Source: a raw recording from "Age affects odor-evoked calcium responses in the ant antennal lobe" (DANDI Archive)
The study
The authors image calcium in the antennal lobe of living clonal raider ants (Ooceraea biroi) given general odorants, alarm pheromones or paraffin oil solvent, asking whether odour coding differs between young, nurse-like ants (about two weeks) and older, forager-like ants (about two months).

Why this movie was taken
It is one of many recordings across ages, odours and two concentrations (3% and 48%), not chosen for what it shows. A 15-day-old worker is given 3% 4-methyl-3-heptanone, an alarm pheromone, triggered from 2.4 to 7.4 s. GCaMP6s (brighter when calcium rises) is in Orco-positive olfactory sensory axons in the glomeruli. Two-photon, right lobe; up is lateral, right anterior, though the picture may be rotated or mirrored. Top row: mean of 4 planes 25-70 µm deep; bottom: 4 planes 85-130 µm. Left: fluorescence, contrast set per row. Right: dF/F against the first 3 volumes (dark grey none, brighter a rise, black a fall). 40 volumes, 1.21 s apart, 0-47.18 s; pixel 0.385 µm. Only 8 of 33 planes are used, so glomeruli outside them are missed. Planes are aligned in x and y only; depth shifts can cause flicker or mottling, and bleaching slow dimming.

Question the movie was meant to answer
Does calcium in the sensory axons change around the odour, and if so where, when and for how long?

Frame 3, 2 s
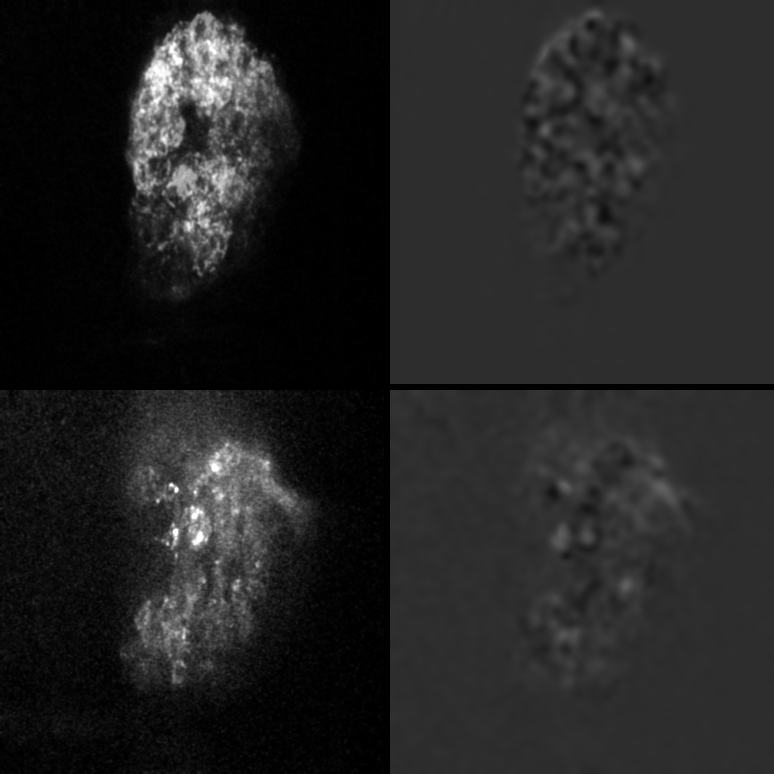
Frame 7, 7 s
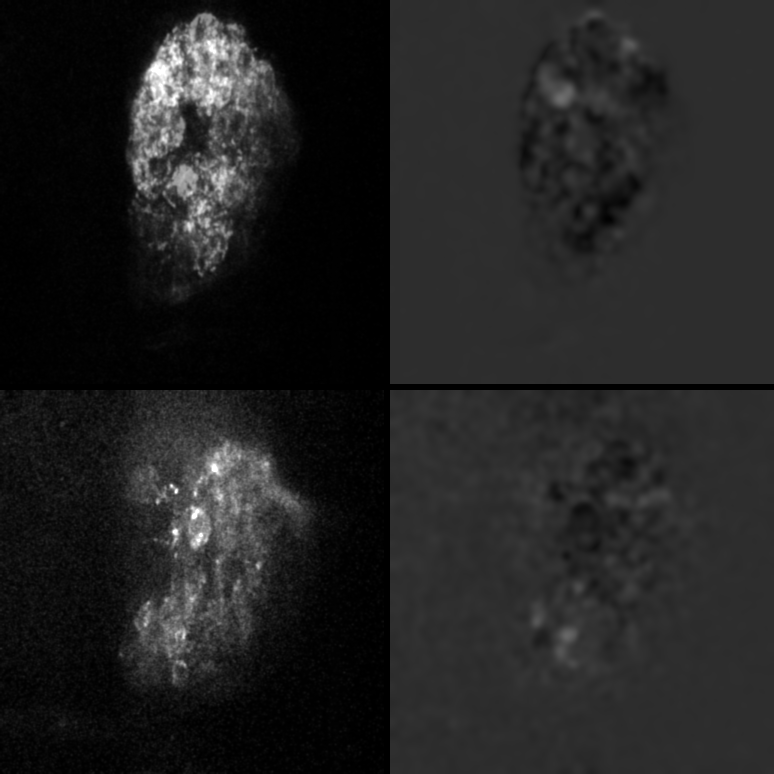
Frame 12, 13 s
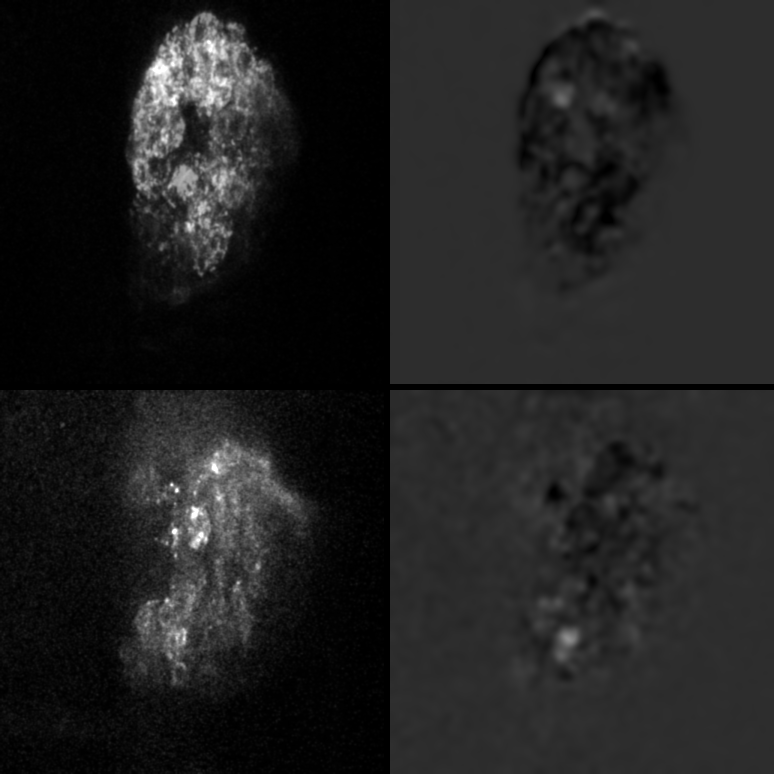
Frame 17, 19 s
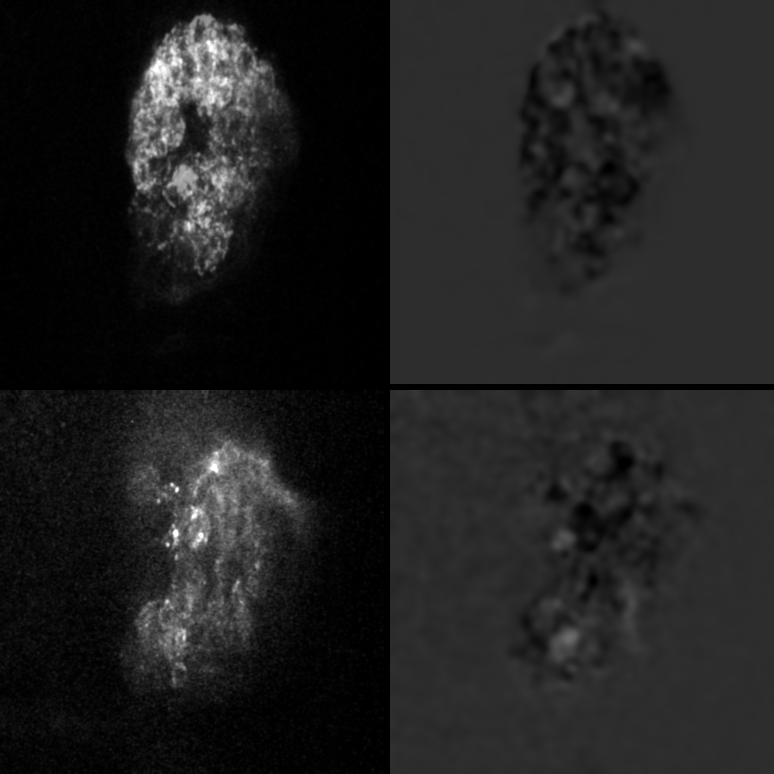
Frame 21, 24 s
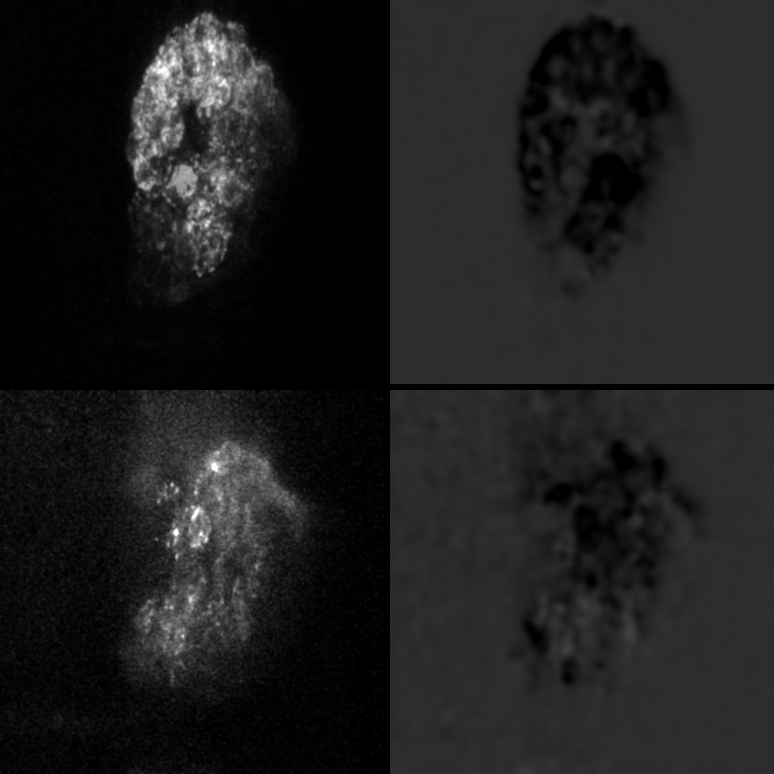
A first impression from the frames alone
One deep glomerulus gains most of its calcium after the pheromone valve has closed and stays raised for about 13 s more. Seen: the patch is faint and ring-like at 6-7 s, strengthens at 8 s, peaks at 10-12 s (nearly 50% by the earlier notes), dips at 13-15 s, recovers at 17-18 s and is still visible at 21 s. The valve closed at 7.4 s. Established: GCaMP6s is slow, but its decay alone should not hold a plateau this long, and sensory-axon calcium can outlast odour in flies (cited in the notes). Inference: prolonged receptor firing, lingering pheromone or slow calcium clearance in this receptor type. A lasting input after a brief alarm cue could keep the circuit alert. The terminal pattern is stable until 12 s, which supports real calcium on the rise. The decay is confounded by depth shifts.

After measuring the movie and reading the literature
One deep glomerulus responds slowly to alarm pheromone
In one recording of one young ant, a small scent-processing unit deep in the brain brightened around the alarm odour and stayed bright until about 18 seconds, some ten seconds after the odour valve nominally shut, but the same dose in a second ant did not give a lasting response and the cause was not tested.

What speaks against the claim comes first. Only one trial of one ant shows this at 3%. The same-dose, same-age ant has a brief response nearby that is gone after frame 11 (0 of 541 null sites exceed it in frames 8-11, 9 of 541 in frames 12-14), though its brain also moves. No solvent, repeat, vapour or full-depth data could be tested.

Within this trial the rise is solid. A patch of glomerulus size near the tapered end brightens in raw fluorescence, by about 50% at peak. Of 340 other deep lobe sites none rises as much in frames 8-11, and of 111 sites compared at matched tissue state none does. Focus cannot account for that.

Persistence is real for some time. At 16.9-18.2 s the patch is +33%, above all 340 sites and, narrowly, above all 111 matched sites. At 19.4-20.6 s it is marginal (1 of 340, 3 of 111), and by 21.8-23.0 s it is ordinary (9 of 340). The reader's 'about 13 s more' should be about 10 s after the nominal valve time. The dip and recovery at 13-18 s may be depth: the signal follows local tissue match (r=0.91), but 7 of 111 other sites do so as strongly, so this is not shown. A bump at 27-29 s is unexplained. Averaging four planes 15 µm apart could reshape this late part.

'Most of its calcium after the valve closed' is nominally right: a third of the peak is present at 7.3 s. But the authors put the 5 s odour at 3 s, and a strong responder first rises at 4.8 s. Vapour may thus remain until about 10 s, an inference. A second, superficial patch is also raised to 18 s, so the deep one is not unique.

Across ants, the same coordinates repeat in 1 of 5 movies: a 20-day-old given 48% ketone, with an oval at +221% and above half-peak until 26.6 s. The older 48% ketone ant has a sustained rise elsewhere (0 of 210 sites through frames 19-20). Long responses therefore occur in this preparation, mainly at high dose.

The source paper scores responses over frames 9-14 and integrates to frame 40, and prolonged axonal calcium is a known class in flies. Whether vapour, firing or calcium clearance sustains it is untested. The finding is real, modest and ordinary.

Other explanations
1. Depth motion makes the whole event: about 5%. Against: checks.
2. Real rise, but depth motion makes the part after about 13 s: about 30%. For: patch follows local tissue match, r=0.91 (0.87, detrended 0.60); an unexplained bump at 27-29 s; depth components alone explain 64-70% of the trace; same-dose replicate brief. Against: frames 15-16 exceed all 340 sites and all 111 state-matched sites. The correlation itself is not special: 7 of 111 other sites are as high, 10 of 111 detrended, so 'dips are depth' is plausible, not shown.
3. Lingering vapour (about 45% as a main contributor). Adsorption in delivery devices is established (PMC6890726); not measured here. The brief same-dose response sits awkwardly with it.
4. Sustained firing or slow calcium clearance in this receptor type (about 25% as a main contributor). Known class in flies. Not separable from 3.
5. Solvent or airflow: about 8%. Paper says solvent gave constant baseline; not tested.
Rivals 2-5 overlap and do not sum to one.
Could processing cause it? Averaging 4 planes spaced 15 µm can mix a glomerulus moving in and out of the planes and can dilute or reshape its course; the 3-volume baseline inflates the peak (83 versus about 50%). Neither explains the rise after state matching; both could reshape the late part.

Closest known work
Nearest: PMC11265976 (opened), the same data: sparse responses in individual glomeruli, scored with late windows. Left as new: only that one 3% trial stays raised to about 18 s, in 1 of 2 ants.
PMC5960692 (opened): fly receptor-axon calcium outlasts odour; 'prolonged' is a median 27% of ORN responses, after 10 s stimuli. Differs: fly, general odorants; positive responses in most glomeruli reached baseline within the 20 s recording.
PMC6890726 (opened): adsorption and desorption in odour devices and need to measure vapour at the antenna. No ants.
PMC2841603 (not opened; listed): odour maps in Camponotus fellah.
The panic-glomerulus predecessor (reference 18) could not be opened at the id tried.

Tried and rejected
Baseline of frames 1-3: rejected, frames 1-2 are another depth state. Depth-only account: rejected for the rise and frames 15-16, kept as possible for later frames. My earlier view that r=0.91 shows the dips to be depth: weakened, since 7 of 111 sites correlate as well. Regression on surrounding-tissue components: decay constant runs from 12 to 29 s, and 6-7.5 s uncorrected, so no decay constant is claimed. Patch matching within a 45 px window: convincing only in rec_16036540; weak spots in the 60 d and heptanol ants. 'Only one glomerulus': rejected. Searches for supersustained responses gave no closer ant case. The fixed-coordinate printout of a check was cut off within rec_16035682, so rec_16034296 was judged from checks only.

